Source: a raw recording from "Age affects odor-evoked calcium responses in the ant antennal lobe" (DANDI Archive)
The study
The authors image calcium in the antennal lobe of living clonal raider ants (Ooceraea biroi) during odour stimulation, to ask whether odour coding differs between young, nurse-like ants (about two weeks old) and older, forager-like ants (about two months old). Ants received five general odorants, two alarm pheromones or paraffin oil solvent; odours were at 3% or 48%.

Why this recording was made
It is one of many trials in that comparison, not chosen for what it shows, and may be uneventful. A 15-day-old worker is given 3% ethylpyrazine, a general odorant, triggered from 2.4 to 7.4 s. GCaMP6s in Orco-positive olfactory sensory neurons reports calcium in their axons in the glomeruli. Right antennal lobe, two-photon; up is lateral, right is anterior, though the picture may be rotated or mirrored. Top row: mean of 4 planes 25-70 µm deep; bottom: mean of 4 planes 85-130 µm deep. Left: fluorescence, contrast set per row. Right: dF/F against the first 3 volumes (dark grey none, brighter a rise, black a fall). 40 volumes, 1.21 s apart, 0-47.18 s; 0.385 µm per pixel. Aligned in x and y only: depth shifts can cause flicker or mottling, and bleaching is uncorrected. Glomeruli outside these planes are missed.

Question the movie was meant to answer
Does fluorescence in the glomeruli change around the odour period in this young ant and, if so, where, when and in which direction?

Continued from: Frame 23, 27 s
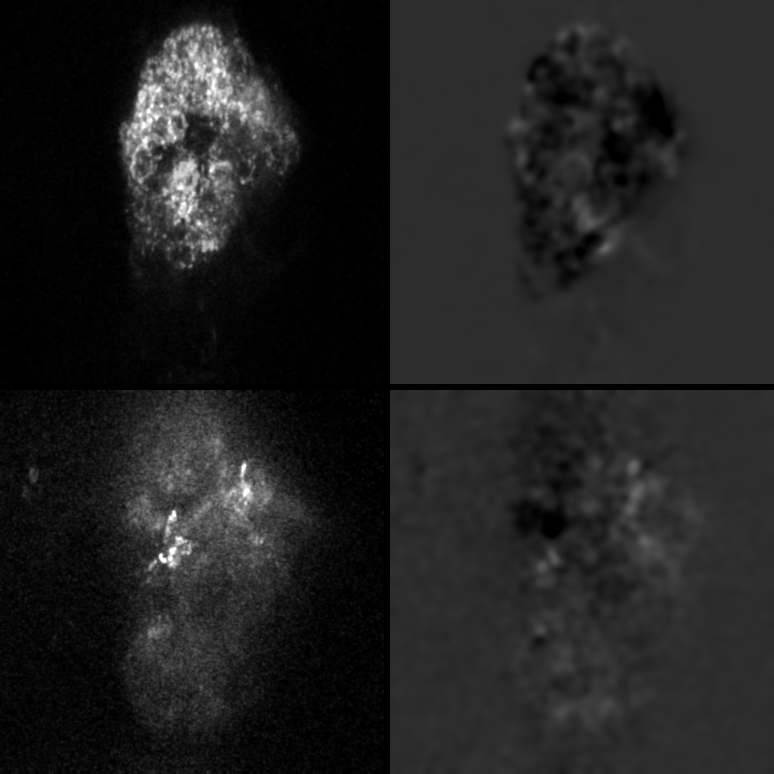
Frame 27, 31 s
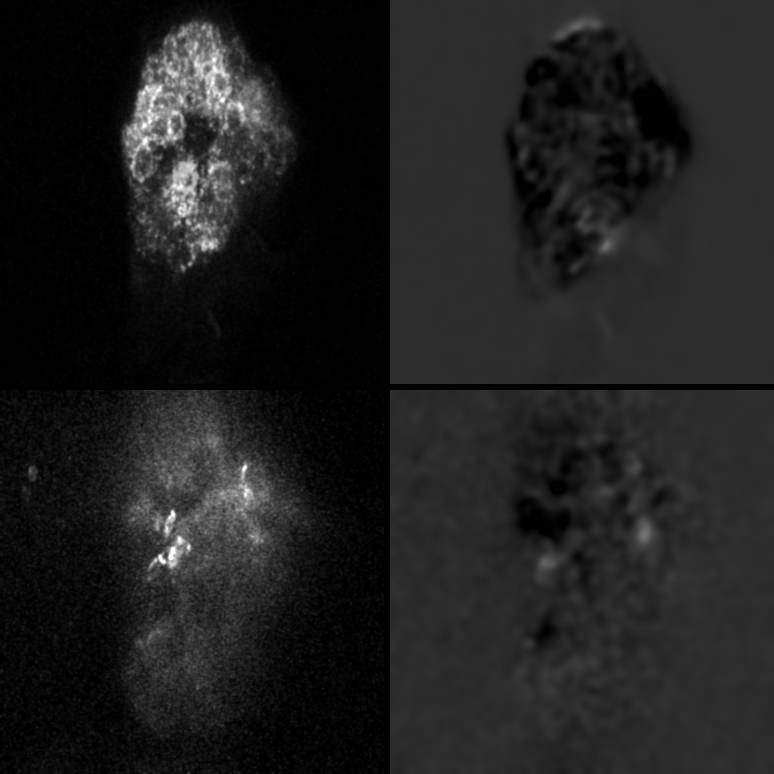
The lobe shifts abruptly 24 s after the odour, bringing the anterior-edge rise to its weakest since it began. From 28 to 30 s the shallow layer changes little and those terminals stay about 15 to 20% above baseline relative to the rest of the lobe; at 31 s they are only about 5% above. The anterolateral fall deepens at the same time, the posterior edge falls and the lateral edge gains a thin, bright crescent. Rings of axon terminals sharpen posterior and anterior to the core. Calcium changes should follow whole glomeruli, so these edge-hugging changes fit a differently shaped section through the lobe, and the anterior-edge dip need not mean that calcium cleared.

In the deep planes, the posteromedial profile rises as an outline at 29 and 30 s, then falls below baseline at 31 s, repeating its earlier behaviour. A compact anterior rise appears at 31 s. Spontaneous input to those terminals is possible, but it arrives with the shift and needs to persist. A spot in the bright posterior cluster brightens at 29 and 30 s, then weakens as beaded profiles there become more continuous, probably axons cut at another depth.

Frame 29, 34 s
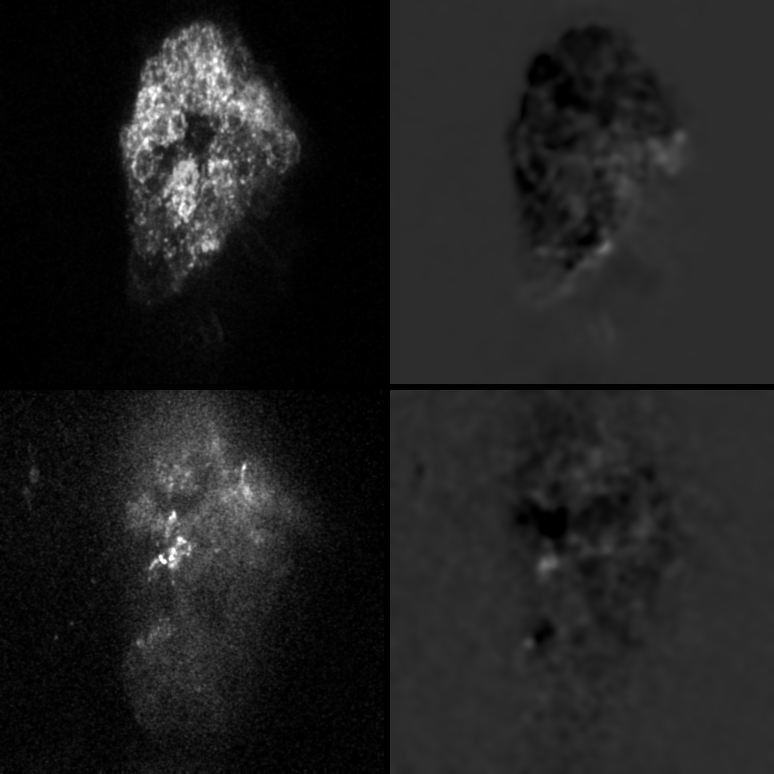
The lobe holds most of its shifted position at 33 s, then seems to slip back partway by 34 s, about 27 s after the odour, and the anterior-edge rise returns strongly. In the shallow layer, the lateral crescent and strong anterolateral fall persist at 33 s and largely vanish together at 34 s. Faint glomerular outlines return beyond the medial tip, as at 2 and 6 s, so tissue nearer the baseline depth is probably back in the planes. A thin rise along the anteromedial edge fits the same displaced border.

Relative to the rest of the shallow lobe, the anterior-edge terminals go from about 20% to nearly 60% above baseline, in the place first raised at 6 s. Calcium lasting from the odour, uncovered as the lobe slips back, could explain this, and other young ants show similarly long responses. Yet the sudden size of the step shows that movement supplies part of it.

The deep anterior rise weakens at 33 s and is gone at 34 s. That decay is slow enough for GCaMP6s, so brief spontaneous input is possible, but the rise came and went with the shift.

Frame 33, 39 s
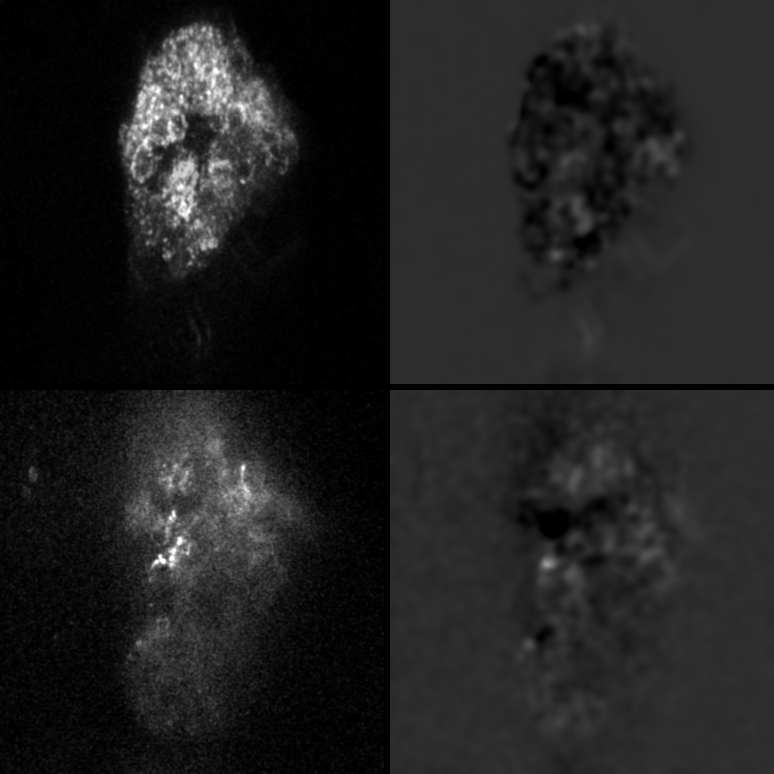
The lobe slides gradually away from its 34 s position and then shifts more sharply at 39 s, about 32 s after the odour, with no new odour-linked response. In the shallow layer, the anteromedial rim rise fades over 35 and 36 s and is gone by 38 s, while the faint glomeruli at the medial tip disappear, as expected if the displaced border leaves the planes. The anterior-edge rise stays in place but weakens from about 60% at 35 s to 20 to 30% by 38 and 39 s, relative to the rest of the lobe, and breaks into mottled patches. Lasting calcium in those terminals remains plausible, seen through a changing section of them.

A rise in the bright shallow terminals medial to the core builds from 36 s and is clearest at 39 s. It is irregular and borders a deep fall. Deep lateral, anterior and medial neuropil also brighten at 39 s, while the fibres outside the lobe change shape. Shared movement explains this combination better than firing in many unrelated receptor types.

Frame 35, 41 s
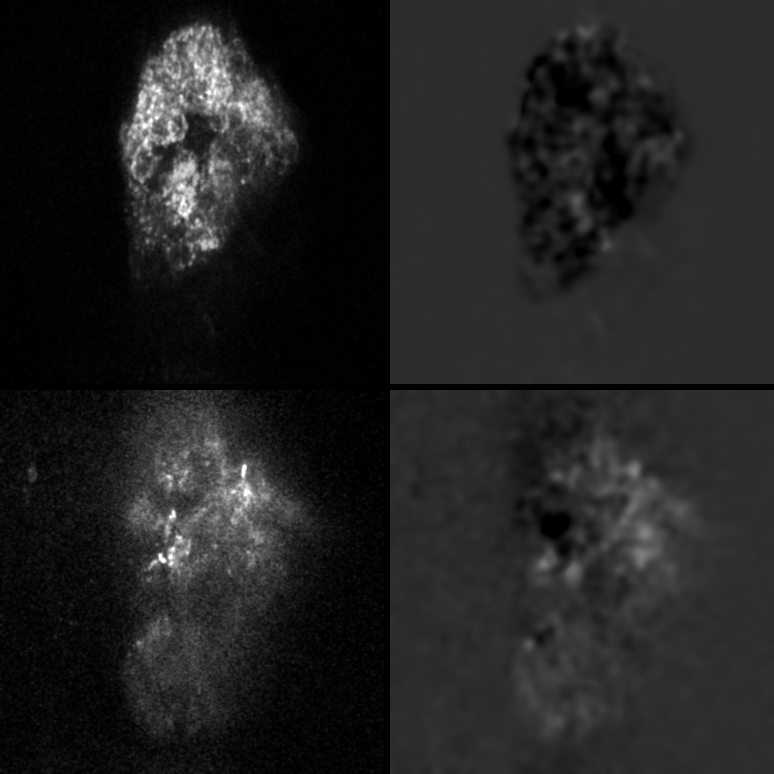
The lobe keeps sliding in depth 33 to 34 s after the odour, giving the deep anterior neuropil another broad rise with no new stimulus. The rise builds over 40 and 41 s, and by 41 s it contains an oblique streak running from the bright anterolateral process back toward the posterior cluster. This is probably an axon bundle or tract coming into the planes, since calcium entering one receptor's terminals should fill a rounded glomerulus. The large, faintly labelled medial region also gains a clearer outline, and the deep posterior fall persists.

In the shallow lobe, a band anterior and medial to the core falls sharply at 41 s as terminal outlines there soften. The medial terminal rise shrinks, so it does not look like lasting spontaneous input. The anterior-edge rise becomes dimmer and patchier but stays about 20% above baseline relative to the rest of the lobe, so lasting calcium there is not ruled out. The fibres outside the lobe fade over the same interval. Calcium activity in some deep anterior axons remains possible, but shared movement better explains most changes in both layers.

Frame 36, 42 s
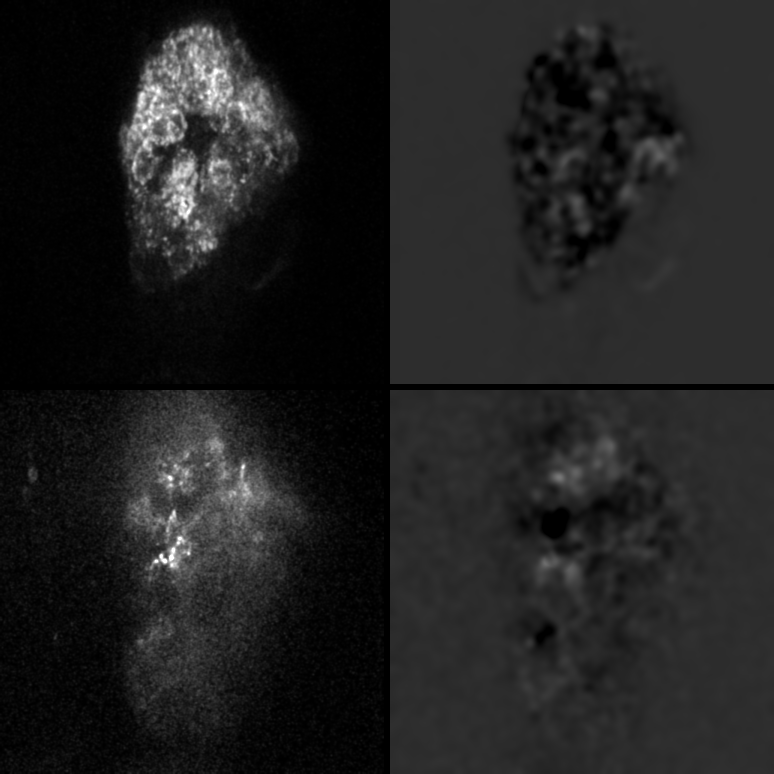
The lobe seems to jump to another depth about 35 s after the odour, so the broad deep anterior rise is lost in one volume. Small falls replace much of it, and the oblique streak loses its contrast as the anterolateral process dims and shortens. GCaMP6s in many receptor types' axons would be unlikely to drop together this fast, which further supports tissue leaving the planes over calcium clearing.

The deep lateral patch, already raised from about 39 s, stays up and stands out more as its surroundings fall. Granular profiles and rounded outlines sharpen within it, as in the lateral cluster at 2 s, so a slow drift bringing these terminals into the planes is likely. Spontaneous firing there is possible because the patch has now outlasted one shift. The posteromedial fall deepens as the profile there fades, while the deep posterior fall persists.

In the shallow lobe, a ring of terminals sharpens anteromedial to the core and the fall beside it shrinks. The anterior-edge rise strengthens to over 40% above baseline relative to the rest of the lobe. A faint fibre also reappears outside the lobe, so movement again changes the size of a rise that may still include lasting calcium.

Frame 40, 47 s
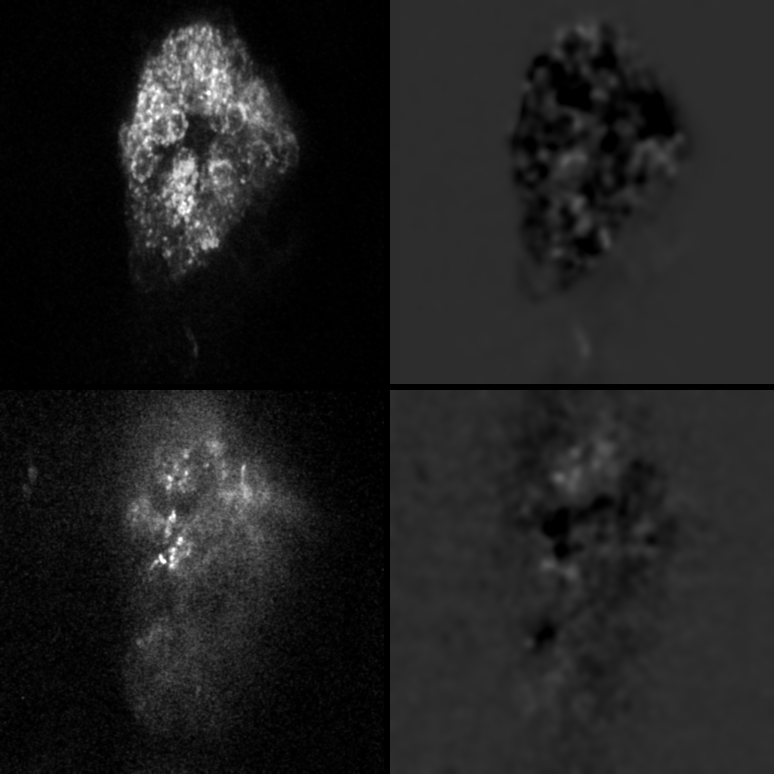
The lobe keeps moving until the recording ends, about 40 s after the odour, but the anterior-edge terminals still stand above the rest of the shallow lobe. Their relative rise dips to about 20% at 44 and 45 s, then returns to 35 to 50%. A strong anterolateral fall develops next to them over 46 and 47 s as rings of terminals sharpen anterior to the core and a fibre appears beyond the medial tip, so tissue displacement is likelier than lost calcium for that fall.

At 45 s the deep anterior rise returns along the anterolateral process and the posteromedial fall shrinks; both changes largely reverse by 46 s, repeating the earlier pairing without a new stimulus. The deep lateral patch outlasts the 42 s position, so tonic or spontaneous input is possible, but its granular, shifting shape and late onset fit a lasting depth offset better.

Overall, 3% ethylpyrazine probably evokes a modest, long-lasting rise in axon terminals at the shallow anterior edge, beginning by about 6 s. Movement changes its apparent size, so neither its amplitude nor its exact glomerulus is certain. Other weak responses, hidden by movement or in unsampled glomeruli, remain possible; bleaching may add to the widespread late dimming.

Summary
Each antennal sensory neuron type probably converges on its own glomerulus, so odour-driven spikes should let calcium into its terminals and brighten that glomerulus in place. At 0 s, resting GCaMP6s outlines packed shallow glomeruli around a poorly labelled core, with bright compact profiles, probably axon bundles, deeper down. The valve opened at 2.4 s, but large changes at 4 and 5 s came with terminal rings sharpening or blurring, so the lobe was probably moving in depth. A shallow anteromedial rise was lost by 5 s, and a small deep anterior spot at 6 s was gone by 7 s. Terminals at the shallow anterior edge instead rose at 6 s and stayed above the rest of the shallow lobe in every later volume, from 5 to 60% depending on lobe position. The deep anterior neuropil rose repeatedly, at 8 to 10, 15, 17, 41 and 45 s, without a new stimulus, and a granular deep lateral patch was raised from about 39 s. Shallow falls were widespread by 47 s, probably from lasting displacement with some bleaching.

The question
Probably yes: terminals at the shallow anterior edge brighten from about 6 s, while the odour is on, and the rise outlasts it. Relative to the rest of the shallow lobe they reach about a third above baseline at 7 s, when the layer closely matches its baseline appearance, and nearly half by 11 s. The same ant brightens there in a second ethylpyrazine trial, as do two other young ants at a similar place, but not when this ant receives an alarm pheromone. My confidence is moderate. The edge also brightened at 2 s, before the odour could act, and its later dips and surges follow lobe movement, so amplitude, exact onset and glomerulus remain uncertain. No glomerulus shows a convincing odour-linked fall, and the deep rises and falls mostly look like movement. Weak or masked responses elsewhere, and unsampled glomeruli, remain possible.

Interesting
First, several shallow glomeruli appear as rings (6, 34 and 47 s). Sensory terminals may concentrate in the outer glomerulus, as basiconic-sensillum axons do in hornets (PMC5469875), leaving the centre to other neurites. I am moderately confident; averaging planes could distort the pattern. High-resolution stacks with a synaptic marker and labelled projection neurons would test it.

Second, the deep anterior rise and the posteromedial profile often change together (10, 15 and 45 s), suggesting recurrent movement, perhaps driven by muscle or haemolymph pumping. I am fairly confident of movement but not of its source. Faster volumes with a calcium-insensitive marker and simultaneous recording of muscle or heart activity would help.

Third, the anterior-edge rise appears to last about 40 s after the valve closes. Odour may linger in the air or on the antenna, or the terminals may clear calcium slowly; a depth offset could also prolong it. My confidence is low for the mechanism. Depth-corrected imaging, solvent trials and a measured odour time course would separate these.

